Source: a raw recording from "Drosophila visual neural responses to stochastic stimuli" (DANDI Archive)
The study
The authors altered ion channel expression in single cell types of the fly motion-detection circuit, to ask how the timing of excitatory and inhibitory inputs sets the speed tuning of motion detection. T4 cells (light edges) receive excitation from Mi1 and Tm3 and inhibition from Mi4 and CT1.

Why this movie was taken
It is one of many recordings, from manipulated and control flies, made to measure response dynamics during visual stimuli; it was not chosen for what it shows. A living female Drosophila with RNAi against the calcium channel cacophony in Tm3 is imaged in the optic lobe by two-photon microscopy (930 nm). The single grey panel is ArcLight fluorescence in Tm3; this voltage indicator dims slightly on depolarisation. The clip is a 59.69 s excerpt (raw frames 1065-1844 of 8498), 195 frames about 0.31 s apart, each averaging 4 raw frames at a stated 13 Hz (a header saying 3 Hz is taken as an error). Averaging hides fast changes, and voltage signals may be too small to see. Stimulus content and times are not stored; stripes or uniform flicker are probably stray light. Frames appear already motion-corrected, which can leave black margins and jumps; bleaching is uncorrected. Contrast is fixed, scale unknown, orientation uncertain.

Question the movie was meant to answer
How does Tm3 membrane voltage behave over time during visual stimulation when cacophony is targeted by RNAi, compared with control flies?

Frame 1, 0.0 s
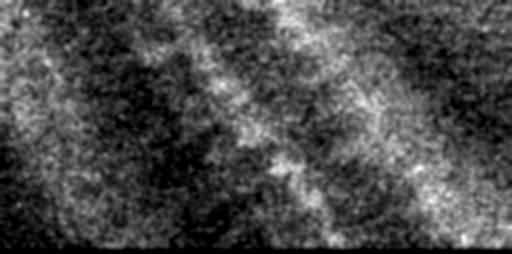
Tm3 is a columnar neuron of the fly medulla. It takes input largely from the lamina cell L1, depolarises to light increments, and sends its axon on to the lobula. On the way, in the deepest medulla layer, it excites T4 dendrites alongside Mi1, while Mi4 and CT1 inhibit them; the relative timing of these inputs helps set which speeds T4 prefers. Cacophony encodes a Cav2-type calcium channel best known for triggering transmitter release, but its current could also shape Tm3's own voltage. The experiment asks whether knocking it down changes the speed or shape of that response.

Here many Tm3 neurites overlap in layered neuropil: ArcLight labels a narrow, beaded band and, parallel to it, a broader bright band, with a fainter, more diffuse zone farther off. The beads are probably arbors or boutons repeated by column, and the bands are probably layers where Tm3 branches, though I cannot assign them to named layers. Weaker signal between the two brighter bands would fit thin connecting axons, but none is resolved.

One frame cannot give voltage, because brightness also reflects indicator expression and membrane density. Depolarisation would appear only as a later, slight dimming against this baseline, and the knockdown's effect needs control flies.

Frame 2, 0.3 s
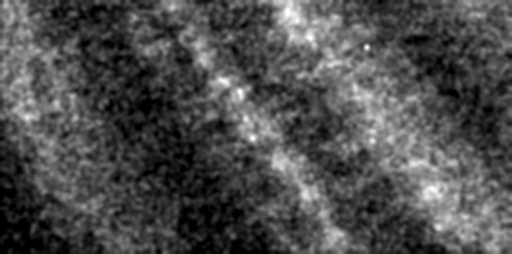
Tm3 shows no voltage change that can be separated from movement over this third of a second. The brain settles between these two frames: a thin motion-correction margin present at 0.0 s has closed, and the clusters of the narrow band become sharper. ArcLight in both bands and in the diffuse zone reads about 2-4% brighter at the same moment. Brightening has the sign of repolarisation, but it is close to the frame-to-frame scatter and comes with refocusing tissue, so movement is the simpler cause. The first frame is therefore a poor baseline.

The fine grain inside the bands reshuffles, and one isolated speck appears at the broad band's edge; these are most likely photon noise, since a real voltage signal should spread along a neurite or arbor.

This does not mean that Tm3 is silent. Tm3 is known to respond to light increments with depolarisation, and the ArcLight change is expected to be small, so averaging over about 0.3 s could flatten a brief response. Neighbouring columns viewing different parts of a stimulus could also cancel across a band. The larger beads persist, which supports their being real neurite structure.

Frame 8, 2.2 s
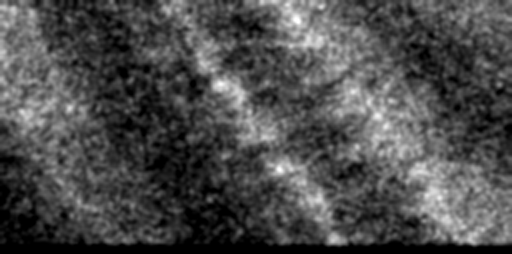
Tm3 still shows no voltage event that stands clear of noise across these two seconds. One bead of the narrow band looks brighter at about 0.6 s and its neighbour at 0.9 s, but both then fluctuate from frame to frame, and no dimming spreads along either band. Such flicker is most likely photon noise, though small local depolarisations and repolarisations could be hidden in it.

The anatomy is clearer: clusters in the narrow band keep the same gaps between them while their grain reshuffles. This strengthens the reading that they are real Tm3 arbors or boutons, plausibly repeated by column, although column identity remains unproven.

The brain probably shifted again near the end, as a black margin left by motion correction reopens at 1.8 s and widens by 2.2 s. Any accompanying movement in depth would bring different membrane into focus, so the altered texture of the broad band at 2.2 s cannot be read as voltage. Nothing here yet reveals an effect of cacophony knockdown.

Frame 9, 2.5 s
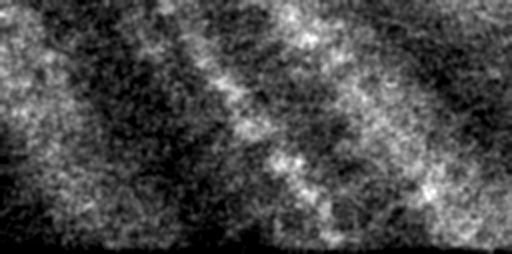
Tm3 again gives no voltage change that can be told from noise and tissue movement. The brain is settling back after its small shift, since the margin left by motion correction narrows and the arbors' overall pattern returns to normal sharpness.

One narrow-band cluster looks dimmer and more elongated while spots in the broad band brighten, but changes this local and this brief are within photon noise, with any leftover displacement adding to them.

ArcLight dimming would be the right sign for depolarisation. If the two bands are arbors of the same Tm3 cells, a depolarisation spreading well through these small neurons should dim matching parts of both. Averaged along their length, both bands do read about 2-3% dimmer than at 2.2 s, but the diffuse zone does not follow, and a step of that size in one frame is ordinary scatter here. It is therefore not good evidence of a voltage event. Local signals could still differ between arbors, and cacophony loss might alter that spread, but nothing here tests it.

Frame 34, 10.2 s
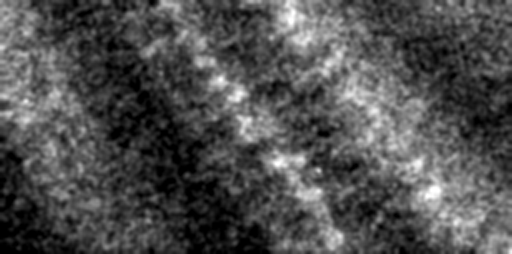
Tm3's ArcLight signal drifts slowly over these eight seconds, in both bands and the diffuse zone together. All three sit lowest at about 4-6 s and brighten by some 3-5% to a plateau at about 7-10 s. Dim first and bright later has the sign of a population that is slightly depolarised and then repolarises, and a shared change is what voltage spreading through the same cells should give. Changes in collected light or in depth could do the same, however, and stimulus times are unknown. Brief responses to light could still average away within each frame.

The brain is steady throughout. The motion-correction margin is gone by 2.8 s, and the narrow-band clusters hold the same places, so sideways movement does not explain the drift. The cluster that looked dimmer and elongated at 2.5 s is compact again, as expected if noise had altered it for one frame. Its neighbours sharpen and blur without order, most likely for the same reason.

A faint oblique strand leaves the broad band toward the narrow one at 8.9 and 10.2 s. It could be a Tm3 neurite linking the layers, and averaging over these seconds brings out several such strands there. Whether cacophony knockdown alters Tm3's response remains untested here.

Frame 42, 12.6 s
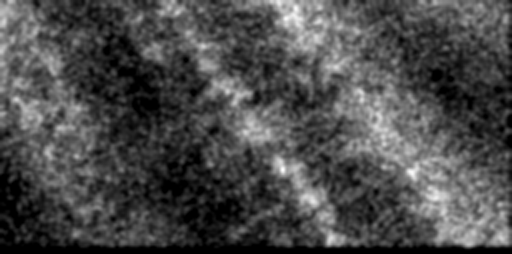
Tm3's arbors dim together for a moment: at 11.4 and 11.7 s both bands and the diffuse zone read about 4-7% below 10.8-11.1 s, and all three are bright again by 12.3 s. The tissue shows no shift in those two frames and its structure stays sharp, so movement is not an obvious cause. A depolarisation lasting about half a second and shared by many columns would look like this. But the dark gap dims too, two frames are only modestly outside the scatter, and a drop in collected light could not be told apart from it.

Clusters in the narrow band look stronger at 11.1 s, thinner at 11.4 s and softer by 12.6 s, but changes in single clusters are within photon noise. A bright speck at the broad band's edge at 12.3 s is gone in the next frame shown, so it is probably noise too.

The brain then moves again: a motion-correction margin barely shows at 10.5 s and is wider at 12.6 s, where the arbors blur and dim, so that last dimming may be only smear or defocus.

The oblique strand that may link the layers is lost in the grain of single frames, yet averaging over these two seconds still shows it at its earlier strength, so it is probably a fixed neurite.

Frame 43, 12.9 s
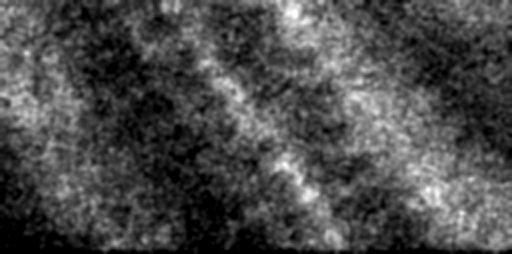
Tm3 again shows no voltage change separable from noise and movement, and the brain appears to be settling back from its latest shift, since the motion-correction margin narrows. As the margin narrows, both bands and the diffuse zone recover about 2-3% of their brightness and the arbors sharpen again, which fits membrane returning after a blurred frame.

Along the narrow band, the middle cluster seems to lose its compact bright core and merge into a more even strip, while the next cluster along joins its neighbour. A dimming core has the right sign for local depolarisation. However, its signal seems spread along the band rather than simply lowered, the whole band is brighter rather than dimmer, and a single cluster's contrast varies this much from frame to frame through photon noise alone. Noise on a fixed arbor is the simplest reading.

The clusters themselves keep their places, so the beading still looks like real structure. Their spacing is uneven, though, so counting beads as columns would be unsafe. The frames still say nothing about the effect of cacophony knockdown.

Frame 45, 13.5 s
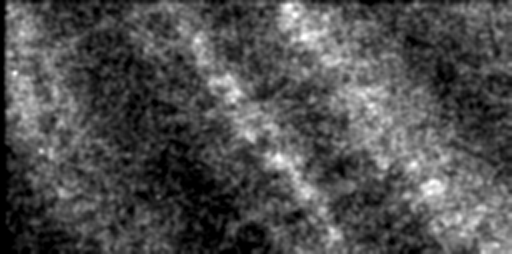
The fly's brain is still moving, now along a different axis, and Tm3 shows no voltage change that stands out from this motion. The earlier motion-correction margin is gone by 13.2 s, but another opens beside the diffuse zone and widens by 13.5 s, so my reading that the brain was settling back was premature. Head or gut muscles could be pulling on the tissue, although nothing here identifies the source.

The broad band reads about 4% dimmer at 13.2 s and returns at 13.5 s, while the narrow band and the diffuse zone do not dim with it. A one-frame dip in one layer during a shift is weak evidence for depolarisation, though a local response cannot be excluded.

The narrow band's clusters have compact cores at 13.2 s and keep a beaded pattern at 13.5 s. This quick reversal suggests that the evened strip at 12.9 s was noise on a fixed arbor. A spot in the broad band looks sharper at 13.5 s, but dense membrane has shown there since the first seconds, so this is not good evidence of repolarisation. Isolated specks in the diffuse zone do not persist in place, as expected of photon noise.

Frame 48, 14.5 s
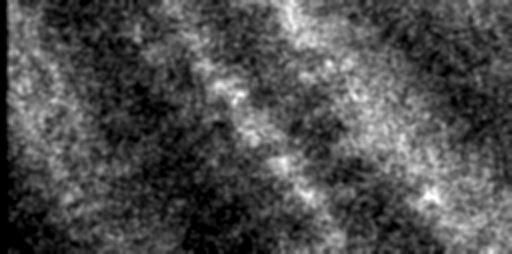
Tm3 shows no shared voltage change over this second. The brain remains displaced rather than settling back, since the motion-correction margin beside the diffuse zone persists and is slightly wider than at 13.5 s. The zones do not move together: the diffuse zone dims by about 4% or more at 13.8 and 14.2 s and partly recovers by 14.5 s, while both bright bands hold or brighten slightly. A depolarisation spreading through whole Tm3 cells should dim the bands as well. The displaced tissue also differs a little in structure from before, with some linking strands weaker, so a small tilt or depth change is the likelier cause. A response confined to one set of arbors cannot be excluded.

The spot in the broad band seen at 13.5 s stays in the same place through 14.5 s. It has been there since the first seconds, so it is probably a fixed patch of dense Tm3 membrane, such as a large bouton or crossing arbors.

A faint oblique strand bridges part of the gap between the two bands at 13.8 and 14.2 s, then is lost in the grain. Its loss in a single frame means little, because these strands are close to the noise; it may be a linking Tm3 neurite.

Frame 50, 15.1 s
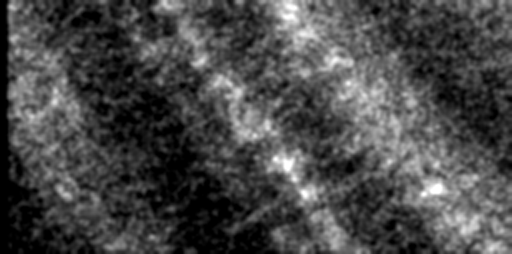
Tm3 shows no voltage change that can be told from movement, but more of its wiring can be made out. A thin oblique strand stands out at 14.8 s in the dark gap between the narrow band and the diffuse zone, and again, longer, at 15.1 s, pointing toward the narrow band. Averaging the earlier seconds shows the same strand at nearly the same strength, so it did not arrive with this shift; two favourable frames lifted it above the grain. It is probably a Tm3 axon. If the narrow band is the deep medulla layer where Tm3 meets T4 and the diffuse zone is lobula, this is where axons should cross between them, but neither identity is established.

The brain stays displaced, with the motion-correction margin little changed. The diffuse zone reads dimmer again at 15.1 s while both bright bands stay near their usual level, which argues against a depolarisation shared by whole cells and fits the displaced tissue.

Two neighbouring narrow-band clusters and the persistent spot in the broad band look brighter and more compact, while a middle cluster opens into a ring-like outline. Brightening would suggest hyperpolarisation, but changes this brief in single clusters are within photon noise.

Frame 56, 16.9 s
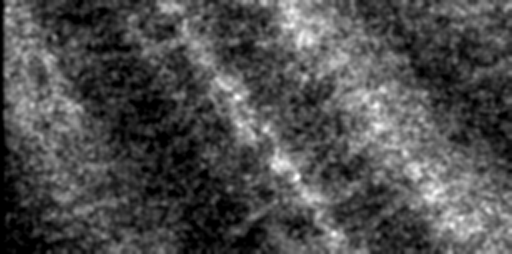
Tm3 shows no voltage change separable from movement over these two seconds, but the case for linking axons gets stronger. The thin strand between the narrow band and the diffuse zone sinks into the grain in some frames from 15.4 s and is clear from 16.3 to 16.9 s. Averaged over the interval it is as strong as before, so it is very likely a fixed neurite whose visibility in any one frame depends on noise. At 16.0 and 16.6 s a similar faint strand lies on the other side of the narrow band, running toward the broad band at a similar slant. This is what Tm3 axons crossing the narrow layer on their way out of the medulla would look like, although one continuous cell is not resolved.

The brain is easing back, as the motion-correction margin narrows. Both bands and the diffuse zone read about 2-4% low at 16.0-16.3 s and recover in part by 16.9 s. A brief shared depolarisation has this sign, but the change is close to the scatter and the tissue is still moving.

The ring-like cluster from 15.1 s does not last, and by 16.9 s the narrow band looks like a thinner strip. Such single-frame shapes are most likely noise on fixed arbors.

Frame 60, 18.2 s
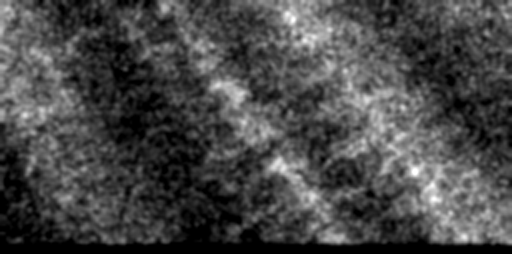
Tm3's two bright bands and the diffuse zone dim together in the last frame, by about 4-7% from 17.8 s. Paired dimming is what I said a depolarisation shared by arbors of the same cells should produce. It coincides with a new brain shift: the earlier motion-correction margin is gone by 17.5 s, then one opens along another edge at 17.8 s and widens at 18.2 s. Movement is therefore a strong suspect.

Simple defocus fits less well. The narrow-band clusters look broader at 18.2 s, but averaged over many clusters they stand out from their surroundings as much as before, whereas membrane leaving focus should lose that contrast. A small depth shift that lowers collected light, or a true depolarisation, would both leave contrast intact, and one frame cannot choose between them.

The narrow band's separate clusters at 17.2 s suggest that the continuous strip at 16.9 s was noise on the same arbors. The probable axon toward the diffuse zone is still measurable at 17.8 and 18.2 s, although hard to see by eye. Curved outlines in the diffuse zone change between frames, so they cannot be read as individual Tm3 terminals.

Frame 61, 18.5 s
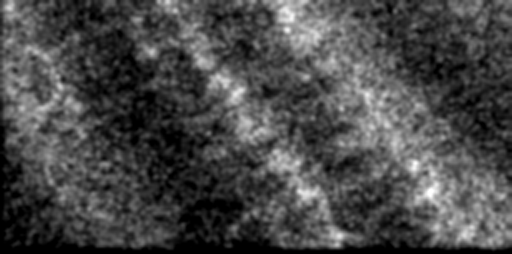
Tm3's shared dimming persists although the brain begins to ease back. The narrow band and the diffuse zone regain part of their brightness, the broad band regains none, and all three still read about 4-7% below 17.5 s. The motion-correction margin narrows, and a thin one appears beside the diffuse zone, so the tissue is not yet back in place. This incomplete recovery neither confirms nor excludes movement as the cause, but it no longer looks like a single spoiled frame. A depolarisation shared by many columns and outlasting the peak of the shift would have this sign, and so would a lasting small change in depth.

The narrow-band clusters look more compact and the middle of the broad band looks fuller, but the contrast of the arbors has hardly changed, so these shapes do not show refocusing.

The broad band's persistent spot stays in place. Short strands at the band's inner edge at 18.2 s have dissolved into grain and cannot be taken as Tm3 branches. The probable axon toward the diffuse zone is weak in this frame, within its usual scatter.

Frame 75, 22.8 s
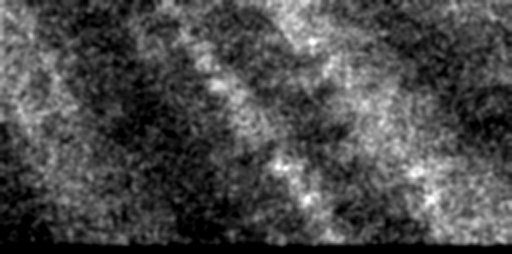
Tm3's ArcLight signal recovers slowly over these four seconds. Both bright bands stay about 2-3% low until about 20 s and are back near their usual level by 21.5-22.5 s, while the diffuse zone lags. The dimming that began at 18.2 s thus outlasts the clear brain shift by more than a second, so smear or brief defocus alone cannot explain it. A depolarisation of many columns that decays over two to three seconds has the right sign. A slow return of the tissue in depth or a drift in collected light could look the same.

The brain is fairly quiet for most of this time. The large motion-correction margin has closed by 18.8 s, only thin ones appear up to 20.9 s, and a wide one reopens at 22.8 s.

The thin strand between the narrow band and the diffuse zone is visible at 20.0 and 21.2 s in its earlier place and with the same slant. Averaged over the interval it keeps its strength, so it is very likely a fixed Tm3 neurite, probably an axon.

Two neighbouring spots in the broad band trade prominence from frame to frame, and the middle narrow-band cluster looks ring-like at 22.2 s. Both spots stay in place throughout, and such short local changes are within photon noise.

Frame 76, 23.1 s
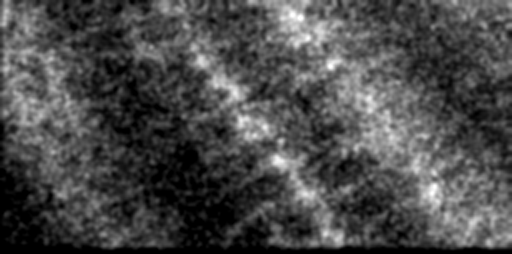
Tm3 shows no voltage change separable from movement between 22.8 and 23.1 s: both bands and the diffuse zone keep their average brightness to within about 1%. The brain is easing back from its shift, as the motion-correction margin narrows slightly and a thin one opens beside the diffuse zone.

The thin oblique strand between the diffuse zone and the narrow band is easy to see again, with its familiar slant. Its fixed place and slant support a real Tm3 neurite, probably an axon, though its join to a narrow-band cluster is not resolved. One frame does not show that it came into focus, since its strength scatters this much anyway.

Single arbors seem to change in opposite directions. The middle narrow-band cluster, soft at 22.8 s, looks more compact, while a cluster farther along loses its bright core and one of two neighbouring broad-band spots fades. Local depolarisation could dim the fading spot, but mixed gains and losses with no change in the average fit photon noise better. None of this reveals an effect of cacophony knockdown.

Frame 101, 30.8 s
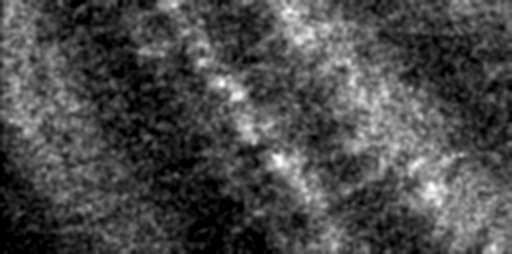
Tm3's membrane signal falls across every labelled layer near the end of these seconds. Both bands and the diffuse zone are brightest at about 25-27 s, start to dim near 28.6 s, and by 29.5-30.8 s read about 6-7% lower. The tissue barely moves: the large motion-correction margin is gone by 24.3 s, only a thin one opens at 29.8 s, and the clusters stay sharp and in place. Sideways shift and defocus are therefore poor explanations.

This has the sign, spread and duration expected of many Tm3 cells depolarising together, for example during a prolonged bright period. The proof is missing, however. The dark gap dims by a similar percentage, so a drop in laser power or collected light, or a uniform depth change, would look the same, and no stimulus time is stored.

One isolated spot in the broad band is clear at 23.1, 25.5 and 27.1 s and merges into the arbor by 28.3 s, a fluctuation close to noise for a single spot. A curved outline nearby at 29.5 s is gone by 30.8 s and is probably noise too.

The probable axon toward the diffuse zone keeps its strength throughout, although single frames hide it. It therefore lies in the resting focal plane.

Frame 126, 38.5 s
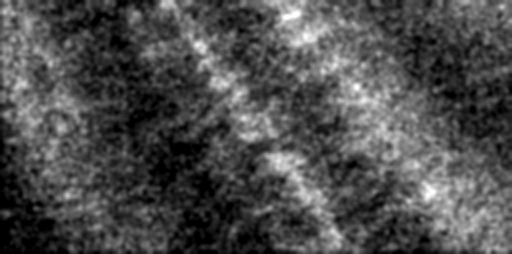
Tm3's shared dimming lasts a little longer and then ends. Both bands and the diffuse zone stay low through 32.0 s, then regain about 4-5% within a frame or two and hold near their usual level through 38.5 s. A repolarisation of many columns would make ArcLight brighten like this. The brain shifts at 31.1-31.4 s, inside the dim period, but the bands are still dim at 31.7 and 32.0 s, after the margin has closed, so the shift does not explain the whole episode. A change in laser power or collected light remains possible, because even the darker gaps follow.

A pair of neighbouring narrow-band clusters looks merged at 36.0 s and softer at 38.5 s, while the arbors on either side look like thinner strips. The band as a whole is not dimmer at 38.5 s, and the clusters' contrast stays within its usual scatter, so this is most likely noise on fixed arbors.

The brain makes small, repeated shifts, with motion-correction margins at 31.1-31.4, 33.2-33.8, 36.0-36.3 and 37.8-38.2 s. Faint oblique strands flank the narrow band at 36.0 s, on both sides and at a similar slant. Averaged over the interval they are as strong as before, so they are probably linking Tm3 neurites at rest in this plane, though continuity through the narrow band is unresolved.

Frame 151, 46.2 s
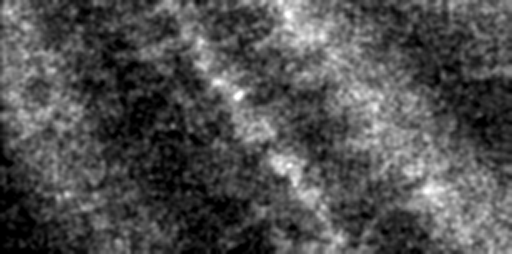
Tm3's ArcLight signal rises and falls in all layers over these eight seconds. Both bands and the diffuse zone brighten by about 3-5% at 40.3-41.2 s. The bands then drop by about 4-5%, staying low from 42.2 to 43.4 s before returning to their usual level. The drop follows a brain shift: a motion-correction margin opens at 41.5 s, widens at 41.8 s, and the arbors are blurred at 41.5 s. The margin is gone by 42.2 s while the bands stay dim for another second, so smear alone is not enough. A depolarisation following a brighter, more hyperpolarised period would have this sign, but so would a small lasting change in depth, and the diffuse zone dims less than the bands. A second, smaller shift comes at 45.2-45.5 s, so this is not a quiet stretch for judging voltage.

The narrow-band clusters look compact by 39.7 s and later alternate between beads and strips, as noise on fixed arbors would make them.

Two neighbouring broad-band spots keep their spacing and their average contrast. They look weaker at 42.5 s and distinct again by 44.9 s, which is within the scatter of single frames. They are probably fixed, dense Tm3 membrane. Without stimulus times or control flies, an effect of cacophony knockdown cannot be judged.

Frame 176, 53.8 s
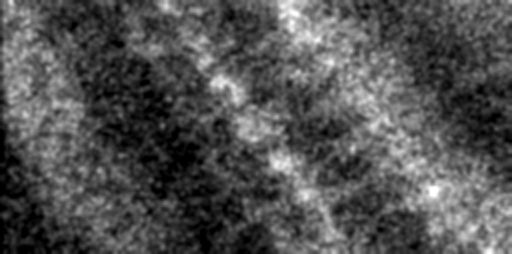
Tm3's two bright bands start this interval bright, drop sharply with a brain shift, and then hold a middle level. At 47.1-47.4 s a motion-correction margin opens, both bands fall by about 7-8% from 46.5-46.8 s, and the narrow-band clusters smear into an even strip. The clusters' contrast falls by about a fifth in that one frame and is normal again at 47.7 s, when the margin has closed and the bands have risen by about 4%. Here movement during the frame, or defocus, is well supported. The bands do not return to their 46.5 s level, so part of the fall was not blur. A small depolarisation, or a drift in collected light, could account for that part.

Further shifts at 51.1 and 53.2 s each leave a margin. Between them the narrow-band clusters hold their places. At the last frame both bands and the diffuse zone have begun to brighten again, by about 2-6% from the frame before.

Of the two neighbouring broad-band spots, both clear at 48.6 and 49.8 s, one then seems to merge into the arbor while the other stays sharp. Both keep their average contrast, so this is probably noise rather than local depolarisation. Any effect of cacophony knockdown remains untested.

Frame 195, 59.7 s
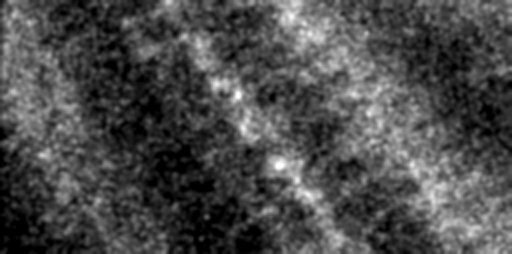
Tm3's signal swings through its largest slow fall of these last six seconds in all layers at once. Both bands and the diffuse zone are about 4% above their usual level from 53.8 to 55.7 s, then fade steadily, and by 58.8-59.7 s read about 6-7% below that peak. A bright phase followed by slow dimming has the sign of hyperpolarisation giving way to depolarisation across many columns. The structure stays sharp and the rise began before the thin motion-correction margin at 54.8-55.1 s, so sideways movement explains little of it. The dark gap brightens too at the peak, so a change in laser power or collected light cannot be excluded.

The broad band's sharp spot softens from 56.6 s and has merged into the arbor by 59.7 s, partly because the whole band is dimming.

Faint oblique strands flank the narrow band at 54.8 and 57.8 s. They keep their strength when averaged over these seconds, so they are probably Tm3 axons resting in this plane.

Across the minute the arbors stayed in place and the mean signal did not decline, so bleaching is negligible. Slow shared swings of a few percent recurred, but without stimulus times they cannot be assigned to voltage, brief responses may have been averaged away, and the effect of cacophony knockdown remains unknown.

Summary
Tm3 carries light-increment signals from the lamina into the deep medulla, where it excites T4 dendrites, and on to the lobula. Cacophony's calcium current could shape Tm3's voltage or its transmitter release; in fly flight motoneurons it carries current in the dendrites as well as at terminals [PMC7426832]. ArcLight in Tm3 shows a narrow beaded band, a parallel broad band and a diffuse zone, probably layers of arbors and terminals, joined by many thin oblique neurites.

Over the minute, the arbors kept their places and the mean signal did not decline, so bleaching is negligible. The main change was slow: both bands and the diffuse zone rose and fell together by a few percent. They were dim at about 4-6 s and bright at 7-10 s, dim at 18-21 s, dim again at 29-32 s (6-7% below 25-27 s), bright at 40-41 s and bright at 54-56 s, with a fall to the end. These swings were well above photon noise.

The brain also shifted repeatedly, notably around 2, 12.6, 13.5-17, 18, 22.8, 31.4, 33.5, 41.5, 47.4 and 51 s. Blur explains the paired softening at 47.4 s. It does not explain the one at 18.2 s, where the clusters kept their contrast and the dimming outlasted the shift.

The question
The movie answers this only in small part. Shared dimming at 29-32 s, with sharp structure and little movement for most of it, is the best candidate for a depolarisation of many Tm3 cells. The dimming from 18 to about 21 s is a weaker one. Neither can be credited to voltage with confidence, because even the dark gaps changed by a similar percentage, as they would if laser power, collected light or depth had changed. Fast responses could be lost in the averaging or in cancellation between columns. Absence of a clear brief response is not evidence that knockdown silenced Tm3. Control recordings seen alongside have slow swings from about 3% to 11%, and another knockdown fly has step-like swings of about 14%. This fly, at about 8%, lies within that range, but stimuli and image quality differ, so the comparison with controls remains unanswered.

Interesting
First, Tm3's layers brighten and dim together over seconds. This may be a response to slow light changes, a change in the fly's state, or an optical drift. Confidence that the swings are real is high; that they are voltage, low. Stimulus times and a voltage-insensitive reference fluorophore would separate these.

Second, thin parallel strands cross the gaps on both sides of the narrow band, at least four in each when frames are averaged. The clearest keeps the same strength all minute, so it is a fixed neurite, hidden by noise in single frames. They are probably Tm3 axons passing through the narrow layer toward the diffuse zone. I am confident that they are neurites, less so of their direction. Sparsely labelled Tm3 cells in a z-stack would test this.

Third, the narrow band's clusters are fixed, and their apparent switching between beads and strips is mostly noise. They may be arbors repeated by column, but the gaps between them vary more than twofold, so one bead per column is unproven. A column marker or receptive-field mapping would test it.

